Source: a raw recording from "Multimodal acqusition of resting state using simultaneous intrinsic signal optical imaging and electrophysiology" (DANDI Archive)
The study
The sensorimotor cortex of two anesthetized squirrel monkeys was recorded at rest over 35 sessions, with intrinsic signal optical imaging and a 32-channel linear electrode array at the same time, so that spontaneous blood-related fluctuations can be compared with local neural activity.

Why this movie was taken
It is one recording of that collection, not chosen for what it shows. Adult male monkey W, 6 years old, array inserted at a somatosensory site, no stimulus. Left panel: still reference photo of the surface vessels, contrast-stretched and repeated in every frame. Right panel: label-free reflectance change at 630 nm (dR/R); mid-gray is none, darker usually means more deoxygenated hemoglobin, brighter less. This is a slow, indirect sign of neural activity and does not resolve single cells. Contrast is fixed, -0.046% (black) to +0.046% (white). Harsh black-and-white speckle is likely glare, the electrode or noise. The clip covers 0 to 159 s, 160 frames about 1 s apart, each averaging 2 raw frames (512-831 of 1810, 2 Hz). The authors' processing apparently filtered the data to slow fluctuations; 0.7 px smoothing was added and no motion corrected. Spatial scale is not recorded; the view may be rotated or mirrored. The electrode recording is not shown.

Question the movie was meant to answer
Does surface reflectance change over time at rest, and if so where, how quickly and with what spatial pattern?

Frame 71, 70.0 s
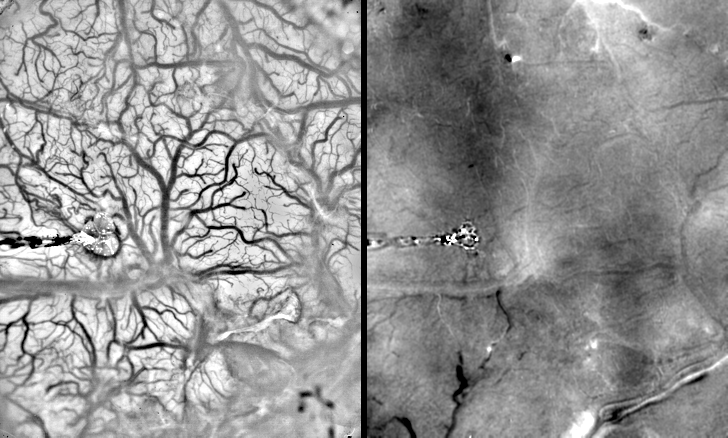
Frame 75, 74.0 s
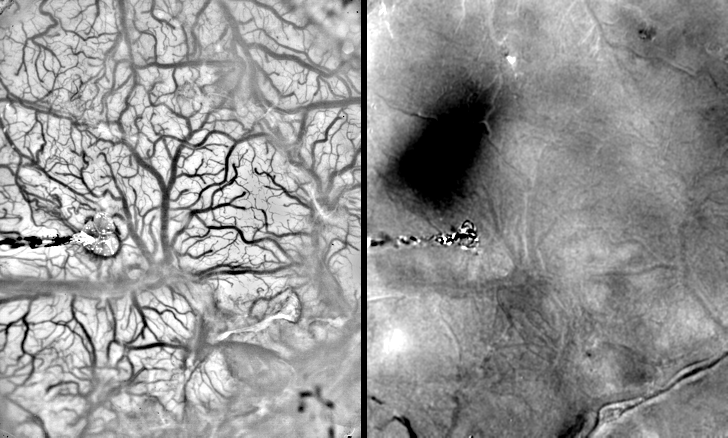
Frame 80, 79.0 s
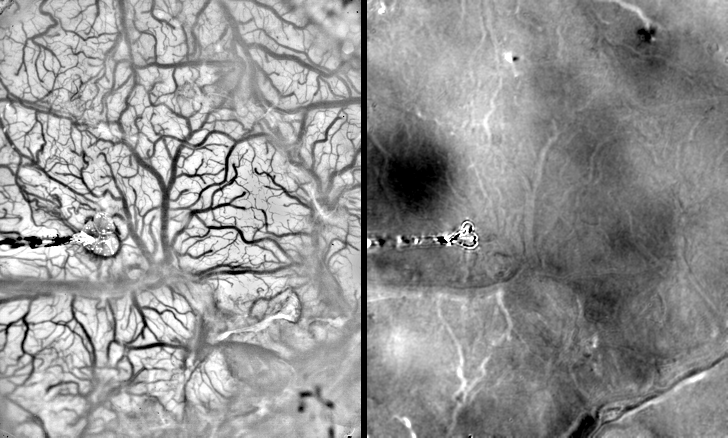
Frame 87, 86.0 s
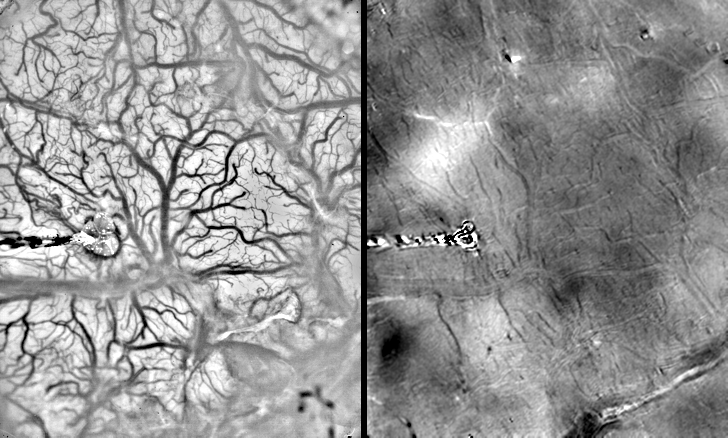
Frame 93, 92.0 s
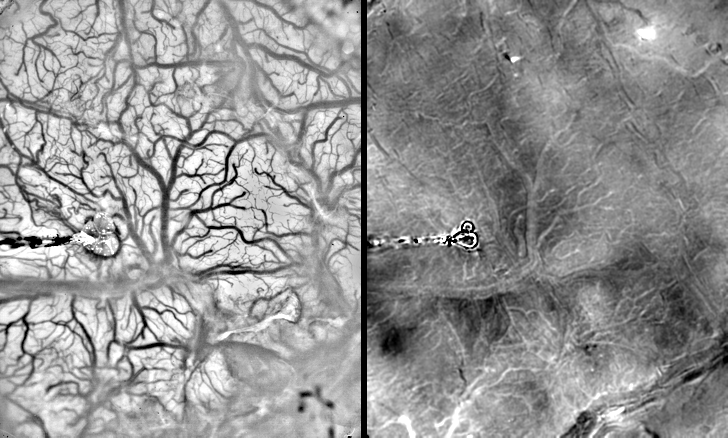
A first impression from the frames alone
Abrupt, very large oxygen deficit that travels, with a clipped surplus following on its path. Seen: a diffuse dark band at 70 s condenses by 72 s into an oval that fills the display range. The oval moves away from the fork and rounds up by 79 s, then reaches the edge of view by 81 s. By then the tissue where it began is clipped bright, and the bright zone extends along the same path by 86 s. Nothing else in the clip is as large or as abrupt. Inference: a rise from diffuse to clipped in 1-2 s, in data filtered to slow changes, suggests the hidden peak is well beyond the display limit. Slow filtering could add a rebound at one point but cannot move the front. A spontaneous synchronous activity burst spreading through cortex with delayed inflow, or a travelling vasomotor wave, would both fit.

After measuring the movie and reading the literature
A lone dark patch drifts across resting cortex
Once, in one of six short resting recordings from two anesthetized squirrel monkeys, a patch of cortex turned strongly dark in red light and shifted about 100 pixels in roughly 10 seconds; its cause is unknown, and the bright patch that follows could be largely a by-product of filtering.

What cannot be tested comes first. The electrode record, a second wavelength and unfiltered frames were not available, so the cause of this event is unknown. It is one event in one of six movies.

What is seen is clear. At about 70 s cortex above the electrode shaft darkened in red light, first as a diffuse band, then as an oval that filled the display range by 72-74 s. The dark patch shifted left and down and reached the picture edge by frame 80; a bright patch appeared behind it and followed nearly the same path until frame 91. These are the two longest of 115 blob tracks in six clips, 105 and 97 px against 61 px for the next.

Clipped values were estimated from unclipped samples. The trough is near -0.10%, about twice the display limit. In extent it is the largest excursion in six clips, but in height only slightly so: 9.9 SD against 8.8, 8.3 and 8.0 elsewhere. 'Very large' is fair; 'well beyond' the usual range is not.

Did it travel? The trailing edge is later in each of 11 position bins, from 77 to 88 s, and an earlier dark episode in the same area shows little such order. One stationary patch explains only 57% of the variance. Yet two fixed patches with different timing explain 89.5%, the core darkens almost at once, and ordered lags occur in all six clips. So timing is staggered, but a true front is not shown.

Could processing have made it? A per-pixel temporal filter cannot shift the dark patch. Two-frame averaging and 0.7 px smoothing are far too small, and removal of a global signal could add only about 0.005%. The bright follower is different: an assumed causal 0.01-0.1 Hz filter would produce a rebound of 0.64-0.74 after 8-10 s, against 0.54 at 9 s observed; a zero-phase one only 0.20-0.22. Only 320 of 1810 raw frames are in the clip, so uniqueness within the recording is untested.

I favour a local haemodynamic transient (65%). A fluid film beside the electrode (25%) remains possible: vessel texture stays within 2 SD of normal, but that test is weak and one measure behaved differently during the event. 'Oxygen deficit' is not established.

The nearest opened paper describes repeated local haemodynamic oscillations with lags in human cortex. What remains new is one isolated strong event in a resting monkey: a single case of a known kind.

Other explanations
1. Local vasomotor wave or staggered perfusion of adjacent territories: about 40%. For: two to three fixed patches fit well; similar lags in all 6 clips. Against: one cycle, not a sustained oscillation. A crossing vessel darkened at 60-68 s and was bright at 86-91 s, but the best lag (vessel about 11-12 s earlier) lies at or next to the edge of the tested range, so it decides nothing.
2. Spontaneous neural burst with a stimulus-like dark response: about 25%. For: darkening at 630 nm is accepted as a lagging sign of activity. Against: about 10 s is slow; isoflurane bursts cross rat cortex in under 100 ms (abstract). The anesthetic here is not recorded.
3. Fluid film, glare or surface change beside the electrode: about 25%. For: smooth oval, unique in 6 clips, next to the shaft. In the left part vessel contrast followed local brightness during the event (r 0.77) but not outside it (r 0.07), and a horizontal-gradient term there was larger than in controls at 71-72 s, so the event may differ in kind from ordinary fluctuation. Against: all these terms stay within 2 SD.
4. Spreading depolarization or seizure: about 5%. Against: small amplitude and recovery in seconds; scale unknown, filtered data.
5. Other: about 5%. Filter or display alone cannot make the dark patch shift, since a per-pixel temporal filter keeps relative timing (inference); it may make much of the bright rebound.

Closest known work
Nearest opened: PMC6099526: exposed human cortex, local slow haemoglobin oscillations with phase variation up to 15 s inside a region, read as possible propagating haemodynamic waves (median 0.5, mean 0.8 mm/s); also a region with increased perfusion only once, in the patient whose seizure was captured. Same: local, seconds-long lag. Different: steady narrow-band oscillation, epilepsy patients, several wavelengths. Left as new: one isolated, large event in a resting squirrel monkey.
PMC12159494 (opened): static and travelling blood-volume events in rats, including vehicle animals, increased by inflammation. Different: ultrasound, repeated oscillation.
PMC10622145 (opened): macaque 630 nm imaging; describes dip, rebound and undershoot of evoked responses. Different: task-evoked.
PMC8343016 (opened): haemoglobin changes spreading in drug-induced mouse seizures. Different: induced.
PMC7835516 (abstract only): burst suppression with shifting focus. Different: rat calcium signal, fast.
PMC3961585 (tried, not in the open collection): about 0.1 Hz oscillations in human cortex, known here only by its citation.

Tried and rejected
Plane-fit R2 as a specific sign of travel: rejected, ordinary windows in 6 of 6 clips pass.
Two-component SVD as proof of travel: rejected, two fixed non-negative patches explain 89.5%.
First reading of the vessel test (no patch-specific change at onset): too strong, since the left region differed from controls in a check. Redone with alignment and a whole-movie baseline: within 2 SD, weak test.
Artery or vein from vessel lag: inconclusive.
Phase map at 1/18 Hz: steady 0-5 s within the core, wraps at the left edge.
Global dimming or global-signal removal: shift elsewhere stays within 0.005%.
Scale: not recorded. If 20-40 um/px, the shift would be 0.2-0.4 mm/s; an assumption, not evidence.

